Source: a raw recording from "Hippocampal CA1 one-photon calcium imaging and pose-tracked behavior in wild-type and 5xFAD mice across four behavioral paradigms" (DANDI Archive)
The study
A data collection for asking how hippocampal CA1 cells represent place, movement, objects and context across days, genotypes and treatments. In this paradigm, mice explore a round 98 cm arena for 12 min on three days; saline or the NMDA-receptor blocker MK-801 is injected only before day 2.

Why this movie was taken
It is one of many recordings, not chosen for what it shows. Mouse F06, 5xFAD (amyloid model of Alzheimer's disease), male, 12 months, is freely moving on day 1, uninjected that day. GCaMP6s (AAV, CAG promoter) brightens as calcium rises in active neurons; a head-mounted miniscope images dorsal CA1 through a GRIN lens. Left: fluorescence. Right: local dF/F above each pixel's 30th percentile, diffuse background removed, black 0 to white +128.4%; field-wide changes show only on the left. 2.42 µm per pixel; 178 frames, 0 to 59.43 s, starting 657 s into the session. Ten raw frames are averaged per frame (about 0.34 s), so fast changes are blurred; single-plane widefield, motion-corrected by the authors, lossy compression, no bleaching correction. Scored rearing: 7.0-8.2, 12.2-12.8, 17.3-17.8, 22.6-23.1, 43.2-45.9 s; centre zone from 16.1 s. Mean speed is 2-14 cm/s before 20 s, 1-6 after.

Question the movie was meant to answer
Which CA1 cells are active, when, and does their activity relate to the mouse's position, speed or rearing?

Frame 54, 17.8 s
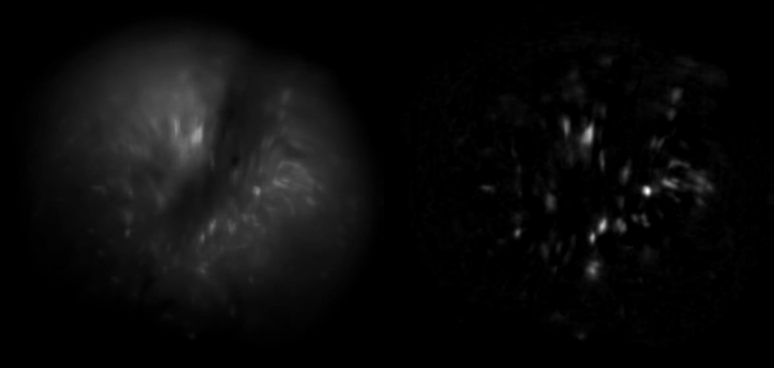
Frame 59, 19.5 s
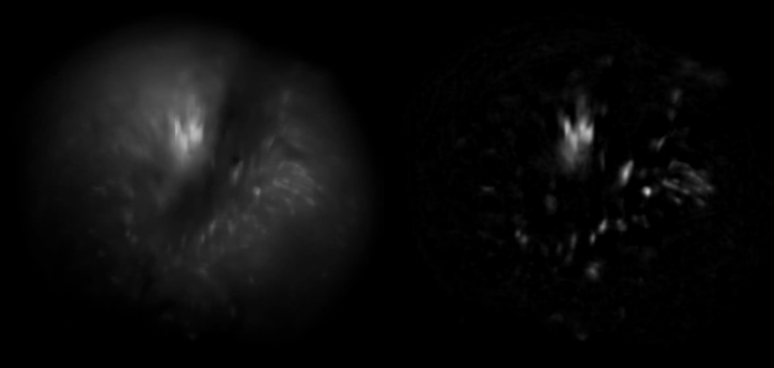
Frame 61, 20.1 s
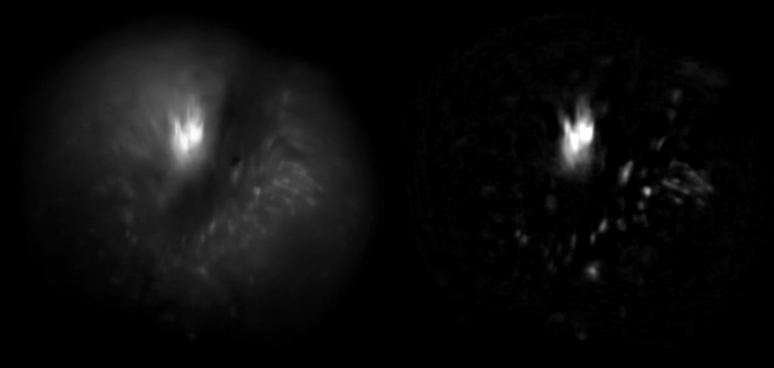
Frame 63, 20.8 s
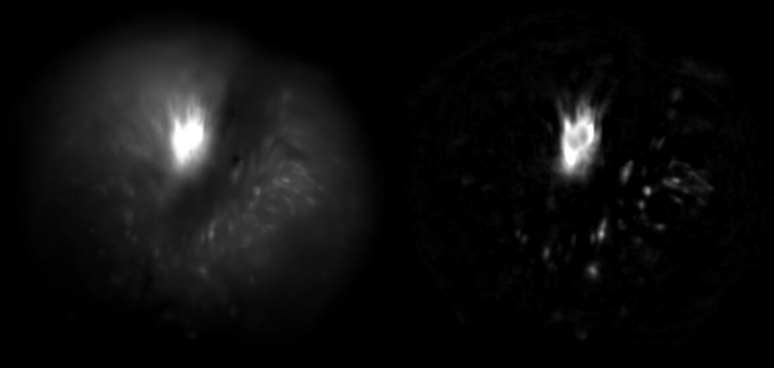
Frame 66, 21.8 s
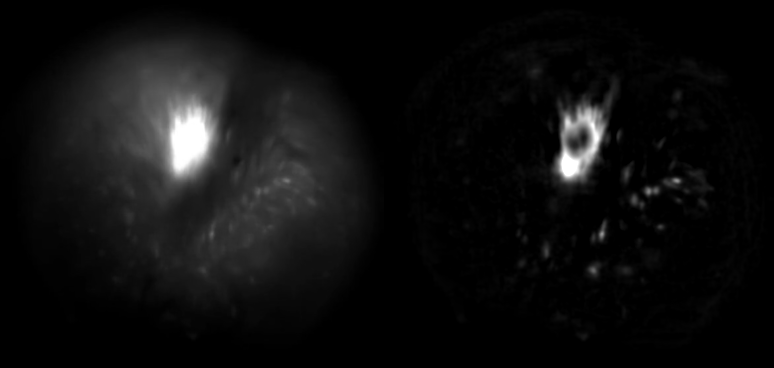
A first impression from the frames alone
Two separate cells ignite a local calcium surge that fills in, spreads and takes over 20 s to drain. Frames: two cells brighten from about 16.8-17.5 s, the tissue between and beside them joins from 18.8 s, raw signal saturates, and the bright area extends toward the vessel and its lower end until about 24 s. It is still visible at 42 s. Established: GCaMP6s decay after one burst takes about a second or more, and slow hippocampal micro-waves are reported with viral GCaMP. Inference: a micro-wave started by a few cells fits better than place-field firing. Ignition from two separated cells is notable because it suggests shared input or a hidden source below focus rather than one hyperactive neuron. Scatter and clipping limit any single-cell claim.

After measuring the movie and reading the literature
Probable known calcium micro-wave, same patch again
A patch of hippocampus about 150-200 µm wide slowly floods with calcium for over 20 seconds; the same mouse surged there twice more in an earlier clip and a wild-type mouse had two surges, so this resembles a known side-effect of strong viral sensor expression, and the two cells that lit first here did not lead the other events.

Untested first: I could not measure cause. There is no electrical recording, low-titre mouse, calcium-independent channel or full-rate unclipped trace.

What is seen. In one event in this 5xFAD mouse, a patch of CA1 beside the vessel fills from about 16.5 s, clips the display from 20 to 30 s and drains past 40 s. Two spots 58 µm apart lead, hold nearly level for about 1.3 s, then new compact sources join. A single scaled pattern fits frames 53-56 and fails from frame 57, before clipping begins. Local-contrast onsets then move to the lower end by frame 69, about 37 µm/s. So cells really are recruited, while scattered light enlarges the outline.

Do two cells ignite it? The counts speak against that. They lead in 1 of 3 events in this mouse. A month earlier, one event began below them and one above, and the pair followed or gave no local onset. In the main clip another cell switched on in the same frames with nothing spreading from it. Being first once is not evidence of triggering. Shared input or a deep source remains possible.

Does it repeat? Five events in 2 of 5 mice: three in F06 and two in wild-type F34. Two other 5xFAD mice and one wild-type mouse showed none in 60 s excerpts. The two earlier F06 footprints overlap the main one by 0.62 (p 0.002) and 0.32 (p 0.052); the second is not significant, and the analysis box favours overlap. A genotype effect cannot be judged from five mice.

Best explanation. These resemble the micro-waves in PMC11265795: local, slow, plateau-like, titre-dependent, in wild-type and disease-model mice. The record gives about 1x10^13 vg/mL, a titre at which that study saw them in most animals, but under a CAG promoter and AAV-DJ. Against this, mine are faster than 5-25 µm/s and smaller than 200-300 µm, and the rise of one wild-type event could be one deep source plus scatter. I put micro-wave at about 75% and focal epileptiform activity at about 12%.

Could imaging have made it? Widefield light summing, ten-frame averaging and clipping distort size, fine order and the dark centre, but not a local stepwise rise lasting seconds.

What is left as new is small: in one mouse, events near one patch a month apart with different starting points. Shared late members hold in 2 of 3 events. The readable record does not mention the events and I found no source paper.

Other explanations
1. One hidden source plus scatter as the full explanation: about 8%. Against: template failure with new compact peaks before clipping in the main clip, cells resolved separately in decay. For: scatter clearly enlarges the area; one F34 event (evA) fits a single template at R2 0.90-0.99 through most of its rise, so that event could be a single deep source. A deep driver in the main event is untested.
2. Focal epileptiform event, 5xFAD-linked or not: about 12%. For: 12-month 5xFAD mouse; no electrophysiology, and 0.34 s averaging would hide fast rhythm. Against a genotype link only: wild-type F34 has 2 events, and 2 of 3 5xFAD mice had none; five mice cannot settle it. The right bank kept its usual contrast (SD 2.4-3.9).
3. Place, immobility or rearing ensemble: about 3%. For: the surge begins as the mouse enters the centre (16.1 s) and slows. Against: tissue-filling recruitment and over 20 s of residual signal. One event cannot test coupling; no behavioural test was run on the other events.
4. Imaging, projection or excerpt artefact: about 1% for the event itself. Single-plane widefield, so out-of-focus light sums into the image and inflates size; 10-frame averaging blurs onset order below 0.34 s; display clipping and per-pixel baselining shape the right-panel ring. None of these creates a local 6 s stepwise rise. Registration stable.
5. Spreading depolarisation: about 1%; it stays local and other cells remain active.

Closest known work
PMC11265795 (Masala et al., eLife 2024; opened): CA1/CA3 micro-waves after AAV-synapsin GCaMP or R-CaMP; 200-300 µm, 5-25 µm/s, plateau-like, titre-dependent; in wild-type, Scn2a epilepsy and APPswe/PS1dE9 mice; authors warn other promoters may do the same. Same: site, locality, slow spread, long plateau, seen in disease and wild-type mice, same nominal titre. Different: CAG promoter, AAV-DJ, freely moving one-photon miniscope, 5xFAD, somewhat faster and smaller here. What is left as new: recurrence near one patch about a month apart with different starting points, in one mouse. PMC12405281 (opened by keyword): 5xFAD miniscope plus LFP; passages shown report no such waves. PMC10998915 and PMC5604087 (abstracts only): GCaMP-linked seizures in dentate gyrus and epileptiform events in transgenic cortex.

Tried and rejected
Pure scatter from the founders: rejected for the main event; not rejected for the rise of F34 evA. Founder pair as fixed leaders: 1 of 3 events. Overlap null: ev2 p 0.002, ev1 p 0.052; masks were limited to a box round the patch, which can favour overlap, so these p values are optimistic. Template tests in ev2 and F34 evB use only unclipped pixels and are weak once clipping starts. Motion: at most 0.8 px in the main clip. 'Across the vessel' is loose: nearly all of the group is on the upper-left bank, with one thin cell at the vessel border.

